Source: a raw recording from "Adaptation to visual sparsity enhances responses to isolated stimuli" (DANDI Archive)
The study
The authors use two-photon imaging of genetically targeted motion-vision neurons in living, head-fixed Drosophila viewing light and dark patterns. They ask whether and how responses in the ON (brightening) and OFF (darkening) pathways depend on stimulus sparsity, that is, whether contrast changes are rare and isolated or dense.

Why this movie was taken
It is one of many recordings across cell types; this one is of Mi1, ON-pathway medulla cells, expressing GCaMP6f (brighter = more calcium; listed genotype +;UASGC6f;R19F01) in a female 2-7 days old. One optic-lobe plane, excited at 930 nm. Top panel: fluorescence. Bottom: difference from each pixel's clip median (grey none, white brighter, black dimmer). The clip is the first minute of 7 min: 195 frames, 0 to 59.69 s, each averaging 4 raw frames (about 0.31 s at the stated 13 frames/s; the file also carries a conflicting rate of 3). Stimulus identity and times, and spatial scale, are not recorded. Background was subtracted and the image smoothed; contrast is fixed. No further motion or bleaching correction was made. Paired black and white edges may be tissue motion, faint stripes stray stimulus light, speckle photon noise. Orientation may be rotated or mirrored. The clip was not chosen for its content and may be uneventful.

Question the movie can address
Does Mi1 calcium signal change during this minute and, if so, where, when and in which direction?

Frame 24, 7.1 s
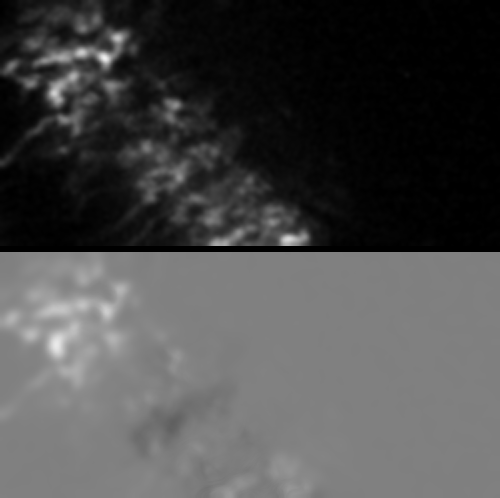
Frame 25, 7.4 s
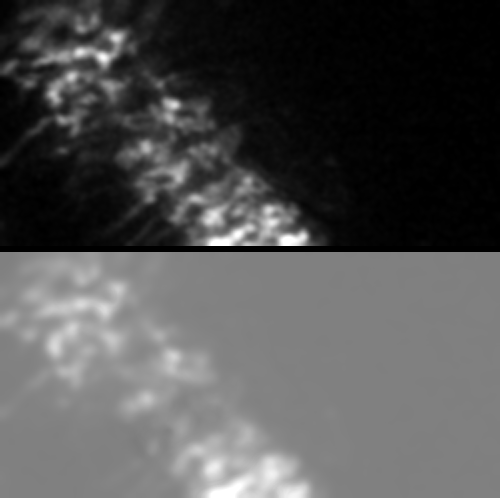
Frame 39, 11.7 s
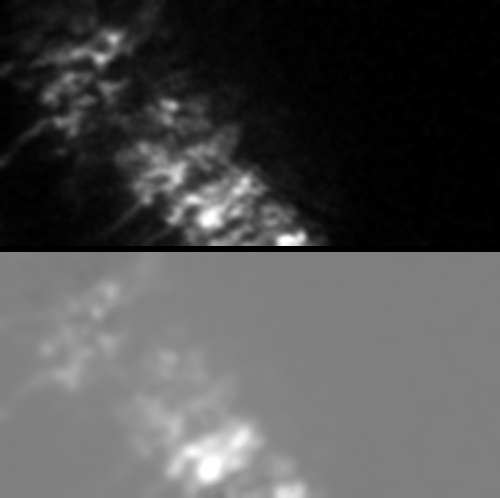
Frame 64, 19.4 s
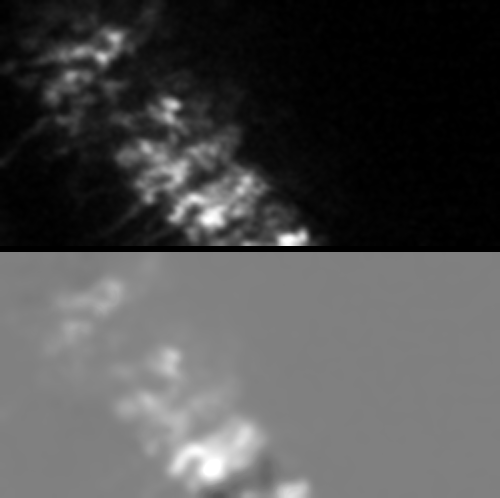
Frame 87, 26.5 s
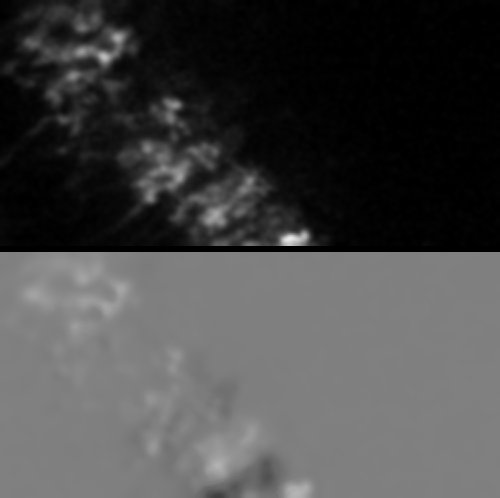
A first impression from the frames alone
Surges may repeat as a four-step cycle of about 24.5 s, beyond the 6 s rhythm and two-way alternation. In the notes, opposite-end surges fall near 7.1, 13.2, 19.7, 25.8, 31.7, 37.8, 44.3, 50.2 and 56.0 s. Each is followed four surges later by one of the same kind, 24.3 to 24.6 s on. Those at 7.1, 31.7 and 56.0 s are strong and led by the opposite end; those at 13.2 and 37.8 s start at the originally brightest end or nearby; those at 19.7 and 44.3 s are weak or partial; those at 25.8 and 50.2 s again reach the opposite end last. A simple back-and-forth would not explain why only alternate members of one direction class are weak. Inference: a four-condition stimulus set, such as four motion directions or two contrasts by two directions, drives Mi1 in a fixed order. An intrinsic cycle is less likely. Only about two cycles are visible, and the conflicting frame rate makes the absolute period uncertain.

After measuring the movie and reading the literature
Fly neuron surges alternate; four-step cycle unproven
In one fly, calcium in a strip of visual neurons surged about every 6 seconds and faded first from opposite ends on alternate surges (9 of 9), probably following a repeating picture on the screen, while a longer four-surge cycle is only weakly hinted at.

Mi1 neurons sit in neighbouring medulla columns, so their calcium maps a strip of visual space. The claim is that surges along this strip, about 6 s apart, follow a four-step order lasting 24.5 s. The tests that would settle it, a stimulus log and the later six minutes, cannot be run here. One fly and one minute give only five pairs of surges four apart.

The surges are real: nine peaks between 7.4 and 56.3 s, without saturation, duplicate frames or notable vertical motion.

The clearest structure is two-step. After each surge one end of the strip fades before the other, and the order reverses each time: 9 of 9 by half-fall time (exact p 0.008), 8 of 9 by a centroid measure (p 0.016), the first surge breaking the latter. This test was chosen after seeing the data, and shifting the centroid window one frame later breaks two further signs. The delays, 0.1-0.2 s, are shorter than one averaged frame, but common sampling phase could produce only -0.075 to +0.007 s. Rise order does not alternate this cleanly.

The four-step evidence is mixed. Against it, only 2 of 5 pairs have clearly matching maps; 13.2 and 37.8 s, said to match, are anticorrelated (r=-0.35). Fractional maps (median p 0.41), fade order (0.40), amplitude (0.19-0.61) and linear residuals (0.48-0.66) show no excess. The weak surge at 19.7 s rides on the highest baseline, and fractional size falls with baseline (Spearman -0.88); the one at 44.3 s is low even so. In favour, the spatial residual correlates best with itself at 24.6 s in 8 of 8 log and 5 of 8 linear variants (p 0.056-0.10 for log), and rise order (median p 0.12) and absolute maps (0.056) lean the same way. The test can succeed: simulated maps with moderate noise were detected in at least 95% of runs.

The cause is inferred. None of five other movies shows this rhythm. Three of five, from different cell types, share pulses and four sweeps at nearly the same clock times, and another Mi1 recording repeats after 39.4 s with r=0.98. Fixed programmes are therefore likely in this dataset, but with other periods.

The source paper was unavailable beyond its abstract. The nearest paper opened, PMC13211874, already shows Mi1 transients with plateaus and a four-direction probe. I conclude that a two-way alternating, probably stimulus-driven rhythm is well supported in this fly, and that a further four-step order is possible (35%). Either would describe the stimulus programme, so the biological interest is low.

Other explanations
(a) Four-condition fixed order of 24.6 s on top of the reversal: about 35%. For: residual peak at 24.6 s, rise order, absolute maps. Against: only 2 of 5 pairs match clearly, log maps and fade order show no gain, most within-parity p 0.05-0.66.
(b) Two-way alternation with differences made by changing baseline, indicator ceiling, adaptation or a partly non-repeating stimulus: about 55%. For: Spearman -0.88 between baseline and fractional size; 9 of 9 fade-order alternation. Against: does not itself predict the 24.6 s residual peak or the rise-order trend.
(c) Pseudorandom epochs that happen to alternate: about 10%. Against: 9 of 9 (8 of 9 by the other measure).
(d) Intrinsic oscillation: under 3%, by inference from regularity and clock-locked responses in other flies; not excluded by a stimulus log.
(e) Motion or focus: under 3%. Unpaired brightening of whole arbors, little vertical shift; horizontal estimates up to 4.3 px are not fully explained, and out-of-plane motion cannot be measured.
(f) Stray stimulus light: under 3% as the main cause. Background follows tissue signal over the clip (r=0.47), but lacks 6.15 s periodicity (0.12, -0.13); background subtraction weakens this test.
(g) Averaging or sampling artefact: unlikely for the alternation. Delays of 0.1-0.2 s are below the 0.31 s averaged frame, so they are interpolated; common sampling phase alone gives only -0.075 to +0.007 s and raster offset would be constant.

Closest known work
Nearest opened: PMC13211874 (passages). Mi1 GCaMP6f two-photon imaging; light flashes give a transient then a sustained plateau; T4/T5 recordings begin with ON and OFF edges moving in four directions, and later stimuli are pseudo-randomised. Same: cell, indicator, response form, four-direction probe design. Differs: another laboratory; no 6 s or 24.6 s cycle in the passages read. What is left as new: only the particular timing of one unlabelled stimulus programme, not a biological result.
PMC8371135 (passages): T5 input neurons, pseudo-randomised bars and gratings with background periods. Same: epoch-based design. Differs: OFF pathway, shuffled order.
PMC8967382 and PMC5435463 (abstracts only, not opened): ON-pathway background, no match.

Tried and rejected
Amplitude as a four-step marker (p 0.19-0.61). Log surge maps (p 0.44), post-surge drop maps (0.13), spatiotemporal derivatives (0.64-0.79) and between-surge activity (mean correlations -0.19 to 0.06): no lag-4 excess. Saturation, repeated frames and vertical motion excluded. Sampling phase as the source of alternation rejected. About a dozen four-step measures were tried, so isolated p near 0.03 (rise order; absolute map) are not strong; both softened to medians 0.12 and 0.056 over variants. Later minutes are not available.

